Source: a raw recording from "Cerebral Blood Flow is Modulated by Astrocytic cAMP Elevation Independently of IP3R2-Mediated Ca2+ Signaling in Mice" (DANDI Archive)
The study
The authors ask whether raising cAMP in astrocytes, which wrap the brain's blood vessels, changes vessel diameter, and whether this needs calcium release through the IP3 receptor type 2 (IP3R2). Mouse cortical astrocytes express bPAC, a bacterial enzyme that makes cAMP under blue light, delivered by AAV.

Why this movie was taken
It is one of many recordings comparing IP3R2 knockout and wild-type mice; it was not chosen for what it shows and may be uneventful. This is a female IP3R2 knockout, 16 weeks, awake; somatosensory cortex from above, one-photon macroscope. Albumin-mScarlet labels blood plasma, so surface vessels are bright. Left: fluorescence. Right: smoothed change from the first 14 s (grey none, white brighter, black dimmer; -5% to +5%). Lines along both walls, bright or dark, mean widening or narrowing; one bright and one dark wall means movement. Blue light is on 14.2 to 15.2 s; dimming of all vessels then is light leak. The clip is 89.4 s, 150 frames, 0.6 s apart, each averaging 3 raw frames, cut from a longer recording. Small sideways shifts were corrected and broad brightness changes divided out; slow, even vessel brightening can come from background bleaching. Scale not recorded.

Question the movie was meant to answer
Does the diameter of surface vessels change after the light pulse in a mouse lacking IP3R2, and if so in which direction, when and where?

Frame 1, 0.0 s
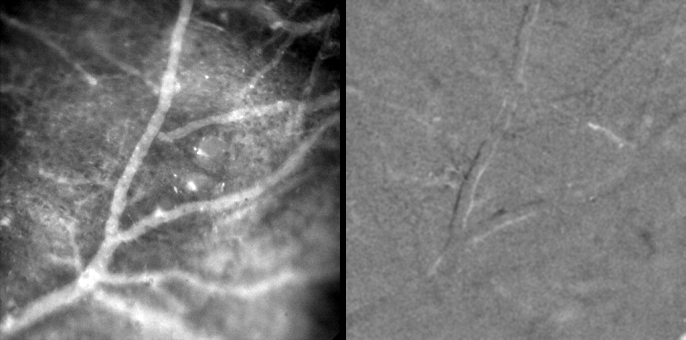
The surface vessels of the somatosensory cortex are filled with albumin-mScarlet, so plasma marks their lumens: a broad trunk joined by several branches, with finer vessels between them. On the surface, arteries feed penetrating arterioles and veins collect the outflow. Smooth muscle actively sets arterial diameter, while veins mostly follow pressure and volume passively. Nothing here labels the wall, so I cannot yet say firmly which vessels are which.

Astrocytes, unseen here, cover the brain's vessels with their endfeet and can release signals that relax or contract smooth muscle. The blue pulse will make bPAC produce cAMP in them. Without IP3R2, their main route for releasing stored calcium is missing, so any diameter change that follows would point to a route that does not need it, perhaps through PKA, metabolism or adenosine.

For now the system is at rest, before light, in an awake animal. The trunk and the branch joining it low down carry one dark and one bright wall, so they are slightly displaced rather than dilated or constricted. One short, thin vessel beside the upper branch is brighter than its own baseline without a dark partner; it probably holds more plasma or is briefly wider, part of spontaneous fluctuation that any later response must exceed.

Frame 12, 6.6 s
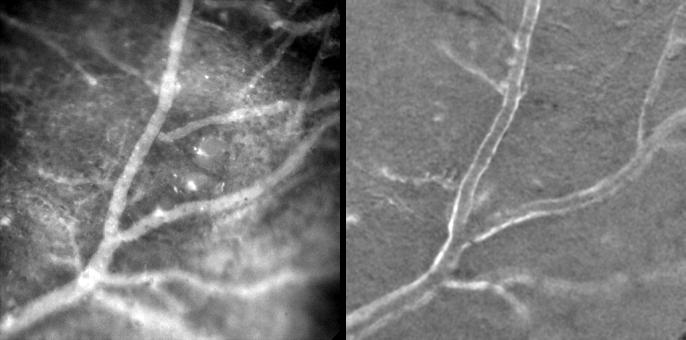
The connected vessel tree dilates well before any light, so this cannot be a cAMP response. For the first few seconds the trunk only fluctuates by about 3 to 4%, narrow at 1.2 s and wider at 3.0 s. It starts to widen at 5.4 s, and by 6.6 s plasma brightens both walls of the trunk and lower branch, along with several fine side vessels, so the main lumens are about 11% wider.

The upper branch stays within 1% of its width, which argues against a field-wide focus or brightness change and suggests a different vessel class. A fast, large swing shared by trunk and fine branches is what smooth muscle can produce: in awake mice, pial arteries reach peak dilation 1.3 to 2 s after a brief whisker stimulus (PMC7481125), while venous volume changes more slowly (PMC7556878). The tree is therefore probably a pial artery with its arterioles, relaxing after brief arousal or in its own rhythm, and the upper branch may be a vein. Passive venous filling from a pressure rise is a weaker alternative; neither behaviour nor wall type is recorded.

This widening also enters the 14 s reference, so mild wall darkening later may partly be recovery.

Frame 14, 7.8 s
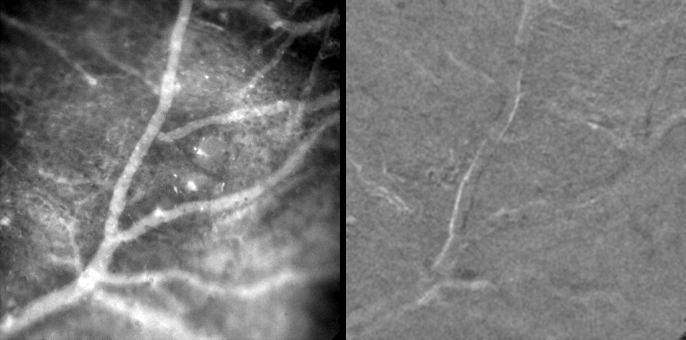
The probable arterial tree narrows again almost as fast as it dilated. Its widening falls to about 7% at 7.2 s and 3% at 7.8 s, when the lower branch is close to baseline, most fine side vessels have faded, and the one joining the lower branch from above has turned slightly dark. The trunk keeps one bright wall with a faint dark partner, which reads as leftover sideways displacement on top of slight widening.

A rise and fall within about 3 s does not need passive venous recoil. Smooth muscle can probably regain tone this quickly after a brief relaxation, and the upper branch, the candidate vein, again hardly changes. Brief brain motion in depth could exaggerate the swing.

One small vessel across the trunk from the lower branch behaves differently: both its walls become clearer as the tree recovers and stay bright. It may be a vessel with separate control or contents, but a local focus shift is possible. All this precedes the light, so it sets the spontaneous background.

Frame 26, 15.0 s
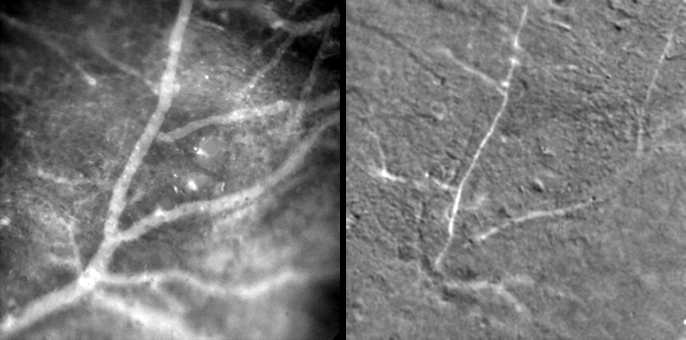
The probable arterial tree does not settle at baseline but narrows past it, before any light. Both walls of the trunk darken from 9.0 s, and the trunk, lower branch and several side vessels are about 5% narrower at 10.2 to 11.4 s. They reach about 4% wider at 13.2 s and return to baseline by 13.8 s. The upper branch again barely takes part. Swings of several seconds around a mean are what vasomotion looks like, the rhythmic contraction and relaxation of smooth muscle; in awake mice it is strongest in arterial walls and weakest in veins (PMC12361817). The earlier widening also raises the reference, which deepens the apparent undershoot.

The small vessel across the trunk keeps its own timing: its walls are dark at 11.4 s and still dark at 12.6 s, when the tree has recovered, so it is probably not one of the tree's arterioles.

At 15.0 s the light is on and astrocytes should be starting to make cAMP. The tree has already begun to widen, by about 6%, although relief-like tissue texture and one dominant bright trunk wall show that brain displacement adds. Light leak would dim the vessels, so it does not explain the bright wall.

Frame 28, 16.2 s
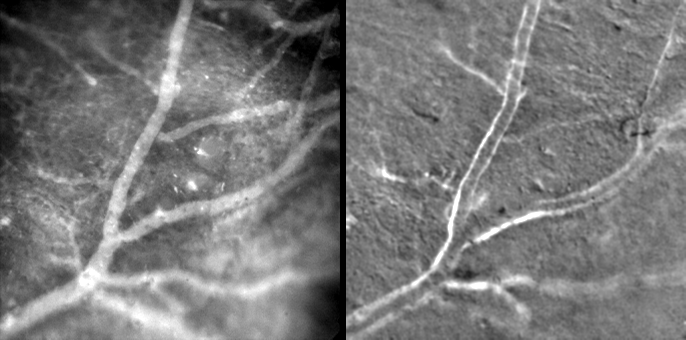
The probable arterial tree dilates just after the pulse, more than in the spontaneous dilation before light. By 15.6 s plasma brightens both walls of the upper trunk and the outer lower branch, and at 16.2 s the main lumens are about 16% wider, against 11% at 6.6 s. One wall of the trunk and of the inner lower branch is much brighter, so displacement adds to the widening. The lowest side branch brightens across its width. The upper branch shows only a faint trace.

The tree was back at baseline at 14.4 s, so the rise falls within and just after the pulse. Several causes fit. The flash may have startled or aroused the mouse. Blue light alone can relax arterial smooth muscle without any light-sensitive protein when the energy is high enough (PMC5290324). Astrocytic cAMP is not excluded by speed: in neurons, currents reporting bPAC-made cAMP peaked about 1.2 s after light (PMC8522238), and astrocytes driven by a light-gated channel raised blood flow within about a second (PMC4468581). None of these needs IP3R2 by itself. Whether the dilation outlasts the earlier transient will help separate them.

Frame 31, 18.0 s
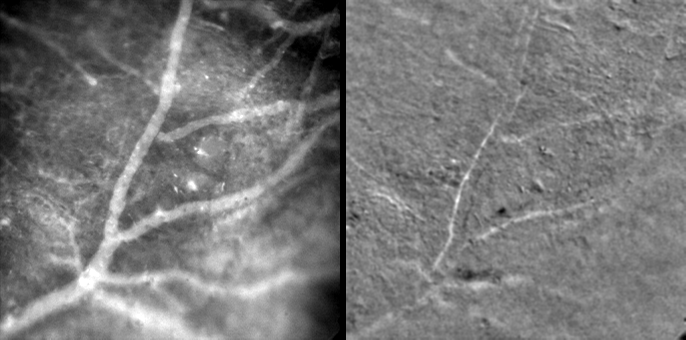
The probable arterial tree holds its dilation only briefly, then loses most of it abruptly. The main lumens stay about 17% wider at 16.8 s, ease to 12% at 17.4 s and drop to 4% by 18.0 s. By then the upper trunk's walls are only faintly bright, and the lower trunk and lower branch keep one weak bright wall, so displacement adds to what remains. The small side vessels beside the trunk have faded or turned slightly dark.

This lasted somewhat longer than the dilation before light, but ended about as fast. In neurons, bPAC-driven cAMP signals took about 10 s to halve (PMC8522238), so a dilation that simply followed cAMP should not collapse this soon. A brief startle or direct light effect fits better, though a rapidly adapting astrocyte signal remains possible.

The upper branch is now slightly wider, by about 3%, and its faint outline persists at 18.0 s as the tree narrows. A small, later swelling is what a vein does as extra arterial inflow reaches it, although a change in focal depth could mimic it. The small vessel across the trunk also shows clearer paired bright walls.

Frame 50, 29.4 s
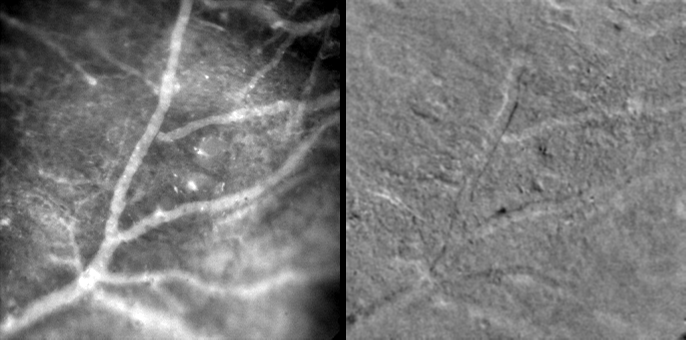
The probable arterial tree overshoots into constriction, then oscillates around its pre-light diameter. It is 4 to 6% narrower at 19.8 to 21.0 s, with dark walls in trunk, lower branch and side vessels. The narrowing nearly clears at 21.6 s, returns at 22.8 s, and gives way to about 4% widening at 24.6 to 25.2 s. From then to 29.4 s the width stays within about 2% of baseline, while a bright-dark trunk pair shows sideways shifts. These reversals repeat the pre-light swings, so they fit vasomotion. No sustained, tree-wide dilation is apparent about 15 s after light onset, when some cAMP should probably remain.

The upper branch behaves differently. It is widest at about 18 to 20 s, by roughly 3%, and another wide, steady vessel beyond it widens by about 2 to 3%; both only slowly lose this by 29.4 s. That lag and persistence fit veins distended by the earlier arterial inflow, as venous volume changes more slowly than arterial (PMC7556878). The matching change in a second vessel makes background bleaching alone less likely, but focus could contribute.

The small vessel across the trunk is clearest at 19.8 s, then fades by 21.6 s. A short segment crossing the upper trunk flashes bright at about 28 s.

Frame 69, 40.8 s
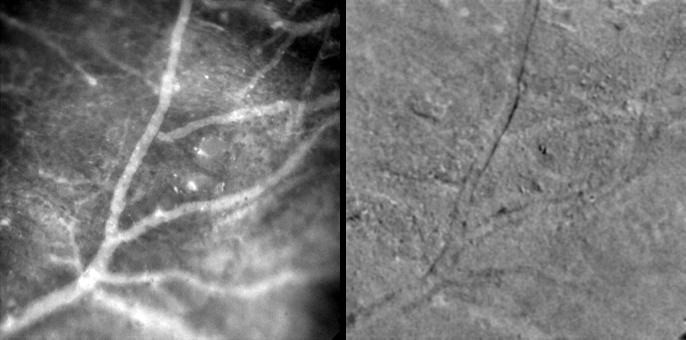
The probable arterial tree swings repeatedly around its pre-light diameter, by about 3 to 4% either way, without a sustained dilation. It is about 3% wider at 32.4 to 33.0 s, about 4% narrower at 34.2 s and 3% wider again at 37.2 s. By 39.0 s both walls of trunk and lower branch are dark, about 4% narrower; this eases at 40.2 s and returns by 40.8 s, mainly in the trunk, where one much darker wall shows that displacement adds.

A thin vessel beyond the upper branch brightens and darkens with the tree, so it is probably one of its arterioles sharing the same smooth-muscle rhythm, though brain motion in depth could mimic part of this. Reversals every few seconds argue against a developing cAMP-driven constriction about 26 s after light onset, and the reference includes the earlier dilation.

The upper branch goes on losing its small widening, and the other wide, steady vessel does the same. A slow return is what venous recoil would give, and the fading of the upper branch argues against bleaching, which would keep brightening it.

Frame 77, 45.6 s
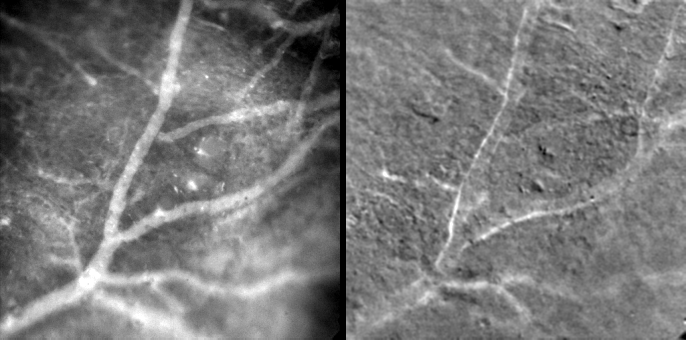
The probable arterial tree dilates again, about 31 s after light onset and with no new light. Its narrowing of about 4% persists at 41.4 s and clears by 42.6 s, and diameters stay within about 2% of baseline through 44.4 s. At 45.0 s the tissue takes on a relief-like texture, a sign of brain displacement, and one trunk wall brightens. By 45.6 s the main lumens are about 8% wider: plasma brightens both walls of the trunk, one far more than the other, along with the lower branch, several side vessels and the thin vessel beyond the upper branch. The lowest side branch is bright with a dark patch beside it, so displacement adds. The upper branch again shows only faint walls.

Displacement followed within 0.6 s by dilation repeats the sequence seen around the pulse. The mouse probably moved, and arousal or the neural activity that comes with movement can relax pial arteries; in awake mice locomotion drives robust arterial dilation (PMC7556878). This supports a startle as one cause of the post-light dilation. A delayed astrocytic effect is not excluded, but would more probably build gradually.

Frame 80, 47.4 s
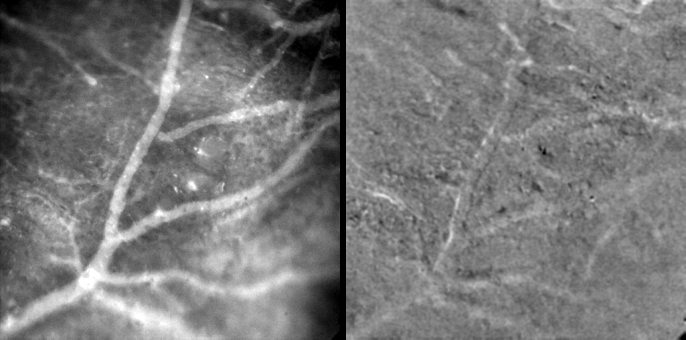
The probable arterial tree reaches full dilation and reconstricts within about two seconds, with no new light. At 46.2 s plasma brightens both walls of the trunk along most of its length, with the lower branch and the vessel beyond their junction, and the main lumens are about 14% wider. This falls to 8% at 46.8 s, when one trunk wall dominates, and to about 1% at 47.4 s, with a faint bright-dark pair in the trunk and a side vessel turned slightly dark.

The speed and tree-wide pattern again favour smooth muscle relaxing briefly and regaining tone, probably after movement. A dilation almost as large as the post-light one therefore needs no light pulse, which weakens any cAMP reading of that event without ruling it out.

The small vessel across the trunk stays bright as the tree narrows, and a short segment crossing the upper trunk brightens at 46.2 to 47.4 s. Parts of the upper branch and a fine curved vessel beyond the lower branch become faintly brighter. Slight venous distension after the arterial inflow could explain the upper branch, but so could a changed focal depth.

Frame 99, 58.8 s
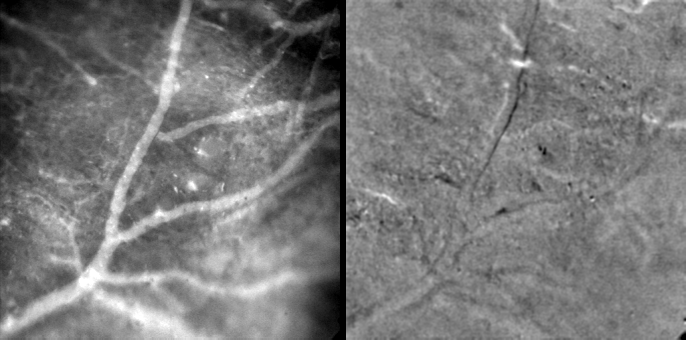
The probable arterial tree keeps cycling between narrowing and widening, with no lasting change about 44 s after light onset. It is about 4% narrower at 48.6 s, 5 to 6% wider at 51.0 s, and about 5% narrower from 54.0 to 55.8 s. It widens by only 2% at 57.0 to 57.6 s and is slightly narrow again at 58.8 s, when the upper trunk's one dark and one faintly bright wall adds displacement. Cycles of several seconds fit vasomotion, smooth muscle tone rising and falling on its own or with small changes in arousal, better than a cAMP-driven response. In awake mice this rhythm occupies about 0.05 to 0.25 Hz (PMC12361817), the range of the swings here.

The small vessel across the trunk stays bright through these reversals, so it does not share the tree's rhythm. The short segment crossing the upper trunk, bright since about 46 s, also stays bright. It flashed for about a second around the pulse and near 28 s, so its content or focus seems to change repeatedly. It may be a fine vessel holding more plasma, but local displacement is equally possible; neither vessel shows paired walls clear enough to call dilation.

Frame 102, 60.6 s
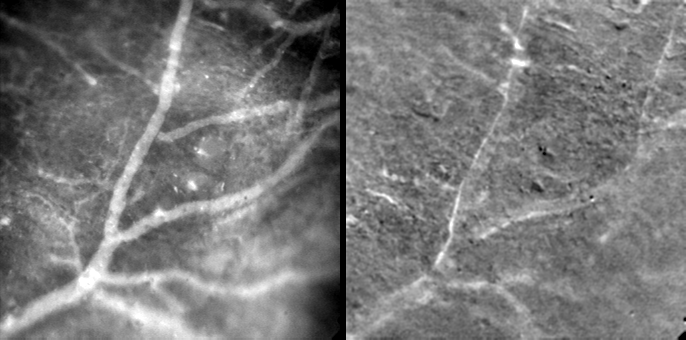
The probable arterial tree widens modestly about 46 s after light onset, again with no new light. Its narrowing eases by 59.4 s, as the dark upper-trunk wall fades. The tissue takes on a relief-like texture at 60.0 s while one trunk wall brightens, so the brain shifts as widening begins. By 60.6 s the main lumens are about 6% wider: plasma brightens one wall along most of the trunk, one side of the lower branch, and the vessels around the lowest junction. The opposite trunk wall is neither clearly bright nor clearly dark, which fits modest widening plus displacement.

The thin vessel beyond the upper branch and the fine side vessels joining the trunk brighten too, so artery and arterioles probably relax together. Displacement with fast dilation has now recurred around the pulse, near 45 s and here, which supports an arousal or movement cause over a cAMP response, although motion in depth could exaggerate it.

The small vessel across the trunk was already bright and barely changes, so it still does not follow the tree.

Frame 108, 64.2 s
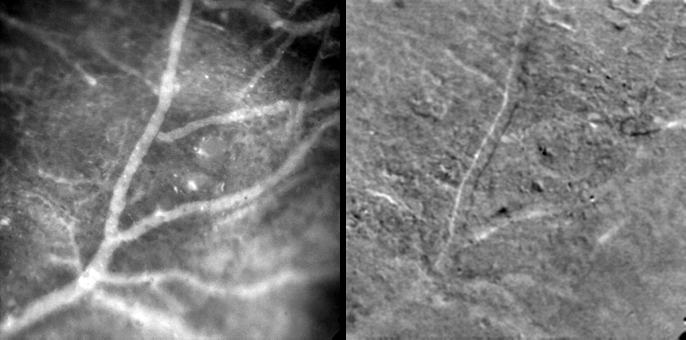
The probable arterial tree narrows and widens again within about three seconds, roughly 48 s after light onset. By 61.8 s the trunk and lower branch are only about 1% wider than the reference. At 63.6 s plasma again brightens one trunk wall, the lower branch and the thin vessel beyond the upper branch, and the lumens are about 6% wider. By 64.2 s most of this is lost and the trunk shows a bright-dark wall pair, so mostly displacement remains. This still fits vasomotion plus brain movement, not a sustained cAMP response.

The short crossing segment on the upper trunk, bright since about 46 s, dims at 62.4 s and is gone by 63.0 s while the tree keeps cycling. That makes slow focal drift and a dilated arteriole less likely. A plasma-rich stretch of slow or stalled blood, replaced by dye-excluding red cells as flow resumed, could do this, though a small local displacement is not excluded.

Near the far end of the upper branch, a dark loop and line deepen by 62.4 s beside a brightened segment and persist. The same loop showed briefly at 16 s and 45 s, just as the brain shifted, so displacement of a fine loop is likelier than a new change in blood content.

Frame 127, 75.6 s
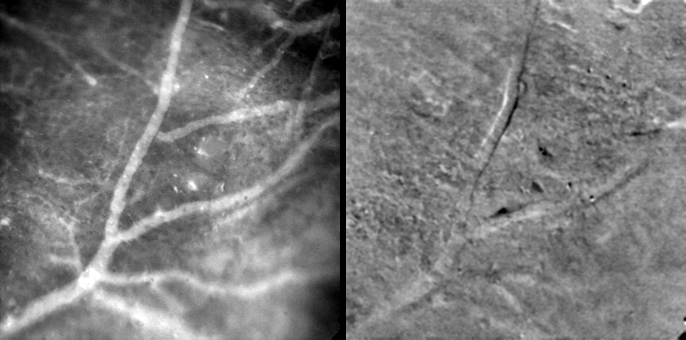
The probable arterial tree continues its small oscillations while lying displaced, and shows no sustained widening about 61 s after light onset. Its width peaks at 2 to 4% above the reference near 66, 69 and 71.4 s, then falls to about 4% below it at 74.4 s and 2% below at 75.6 s. The trunk keeps a bright-dark wall pair throughout, and its dark wall strengthens by 75.6 s, when the outer lower branch gains a similar pair, so the brain has mainly shifted in a way the correction did not remove. Swings this small and reversible fit vasomotion; a slow cAMP-driven constriction should darken both walls and stay.

The small vessel across the trunk, bright since about 46 s, weakens after 72 s without a matching change in the trunk. The short bright stretch beyond the lower branch changes length, then fades too. Plasma-rich blood being replaced by red cells would explain both, although focus remains possible.

The dark loop near the upper branch fades while its neighbouring dark line stays, so the two features may have different causes or lie at different depths.

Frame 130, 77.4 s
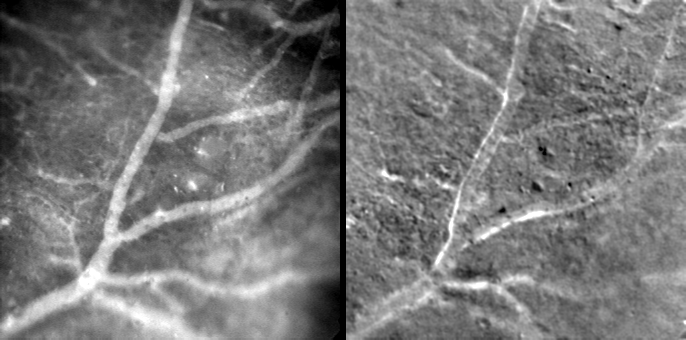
The probable arterial tree dilates again, about 63 s after light onset and with no new light. The trunk's bright-dark wall pair weakens at 76.2 s. By 76.8 s its dark wall is gone, and plasma brightens the opposite wall, the lower branch and the lowest side branch, with the main lumens about 4% wider. By 77.4 s both walls of the upper trunk are bright and the tree is about 9% wider. Lower down one wall dominates, and the lowest side branch has a dark band beside it, so displacement adds there.

Fine vessels joining the trunk and the thin vessel beyond the upper branch brighten together, while the upper branch gains only faint walls. Trunk and fine branches widening within 1.2 s again fits an artery and its arterioles relaxing together, probably with movement or arousal, beside a vein that hardly responds. A delayed cAMP dilation would more probably build slowly and last.

The dark line near the upper branch's far end becomes a small loop, then vanishes as the tree shifts, which again favours local displacement.

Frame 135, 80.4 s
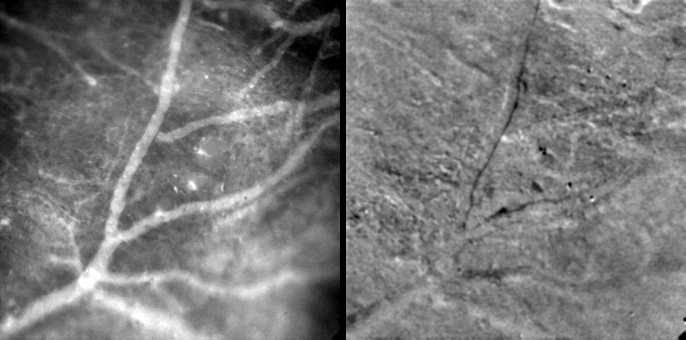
The probable arterial tree reaches full dilation and then reconstricts, ending slightly narrowed about 66 s after light onset. At 78.0 s plasma brightens both walls of the upper trunk and of its continuation beyond the lowest junction, and the main lumens are about 12% wider, so the dilation is real and spans the main vessel. Half of this is lost within 0.6 s; the rest eases slowly, to about 3% at 79.8 s. Within the next 0.6 s, the bright trunk wall and lower-branch wall vanish while their opposite walls turn dark, and fine vessels joining the trunk go from bright to slightly dark.

This last step is probably the brain settling back, since the relief-like texture weakens too, combined with narrowing to about 3% below the reference, because the dark walls have almost no bright partner.

After the fast first fall, the slower phase suggests that smooth muscle regained tone more gradually than near 47 s. Dilation followed by mild undershoot again repeats the pre-light cycle, with no sustained response attributable to cAMP.

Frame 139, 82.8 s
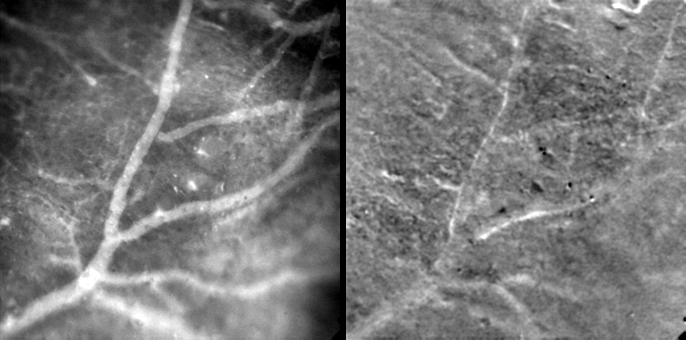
The probable arterial tree recovers from its slight narrowing and widens again about 68 s after light onset, with no new light. It is about 4% narrow at 81.0 s. By 81.6 s the lower branch's dark wall has largely cleared, while the trunk keeps a bright-dark pair that points mainly to displacement. The tree is back at its reference width at 82.2 s, as plasma begins to brighten the lower branch's outer wall. By 82.8 s that wall and one trunk wall are clearly bright and the trunk's dark wall has vanished, with the lumens about 5% wider, so modest widening adds to displacement.

Fine vessels joining the trunk, the lowest side branch and the thin vessel beyond the upper branch brighten together in the last 0.6 s, while the upper branch changes little. This shared, rapid swing again fits smooth muscle relaxing along an artery and its arterioles, although motion in depth could mimic part of it. The lower branch's earlier recovery could reflect local displacement, so it does not show where the relaxation began. Another reversal within about 2 s argues against a sustained cAMP-driven constriction or dilation.

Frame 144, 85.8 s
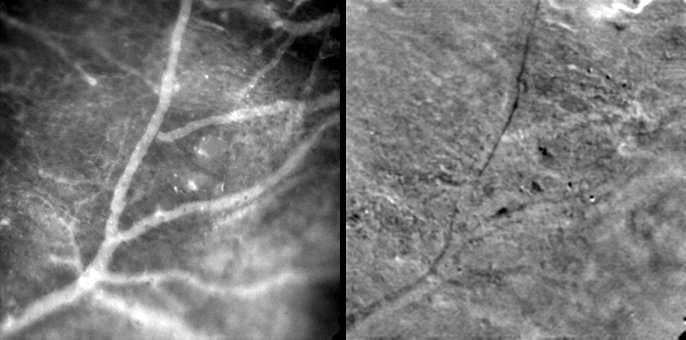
The probable arterial tree reaches a modest peak of dilation at 83.4 s, about 8% wider, loses it over about two seconds, then narrows below its pre-light diameter about 72 s after light onset. Plasma brightening eases in the trunk, fine vessels and lower branch from 84.0 s, and the trunk is near baseline by 85.2 s. By 85.8 s the tree is about 4% narrow: a dark line follows the upper trunk's wall facing the upper branch, while lower down the darkening lies mainly on the opposite wall and continues past the lowest junction; the lower branch darkens slightly too. With almost no bright partner, this fits narrowing plus some displacement. Another dilation and undershoot fits smooth muscle relaxing and regaining tone, rather than a sustained cAMP response, although the sudden last step may include brain motion.

The earlier crossing segment on the upper trunk brightens again with this dilation and clears as the tree narrows, so its brightness may partly reflect local displacement. Near the far end of the upper branch, a curved bright feature appears by 84.6 s and persists, probably from local displacement, though redistributed plasma is possible.

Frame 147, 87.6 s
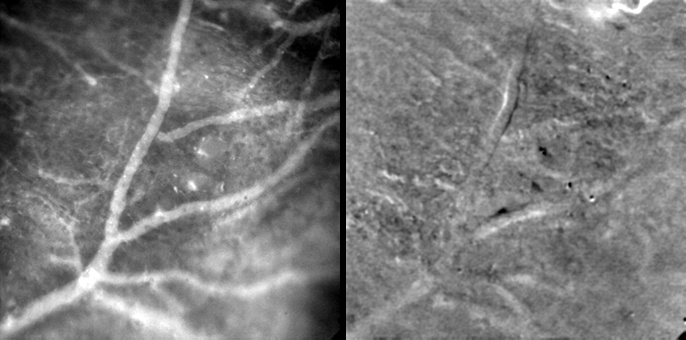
The probable arterial tree loses its narrowing and returns to its pre-light width about 73 s after light onset, again with no new light. At 86.4 s it is still about 4% narrow and the dark wall of the upper trunk persists while its opposite wall starts to brighten, so displacement takes over there and still dominates at 87.6 s. Lower down, the trunk's darkening clears by 87.0 s. Plasma then brightens a broad streak along the inner lower branch, and by 87.6 s faintly brightens the trunk's continuation and the lowest side branches, with the average lumen width back at the reference.

The streak lies within or along one side of the lumen with no clear partner wall, so uneven plasma and red-cell streams or displacement could explain it as well as widening. Recovery within about 1.2 s again favours ordinary fluctuation of arterial tone with brain movement over sustained cAMP-driven constriction.

The curved feature near the upper branch's far end fades at 86.4 s and is gone by 87.0 s, which strengthens the displacement reading.

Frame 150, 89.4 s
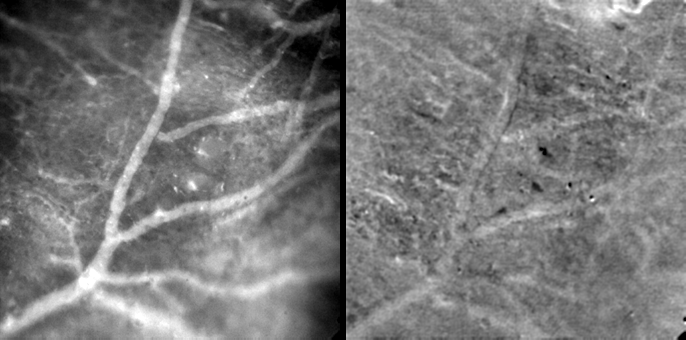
The probable arterial tree ends at its pre-light diameter about 75 s after light onset. The trunk's bright-dark wall pair weakens at 88.2 s. At 88.8 s its dark wall disappears and plasma thinly brightens the opposite wall, with lumens about 2 to 3% wider, but by 89.4 s the width is back at the reference and the dark wall partly returns, so brain displacement dominates. The lower branch's streak and its dark neighbour fade together, which favours displacement over the plasma streaming I suggested. The trunk's faint, even brightness may be background bleaching.

Overall, the tree dilated and constricted before and after light, as an artery with active tone would. The post-light dilation was the largest, about 17%, but it lasted only 2 to 3 s, and dilations of 11 to 14% occurred without light. A startle, a direct effect of blue light on smooth muscle and astrocytic cAMP all remain possible causes. No sustained dilation or constriction is visible. If cAMP caused the brief dilation, IP3R2 was not required for it; if not, the recording is silent on IP3R2. bPAC expression and cAMP were not measured, a wild-type comparison and a light-only control are needed, and motion could hide a small response.

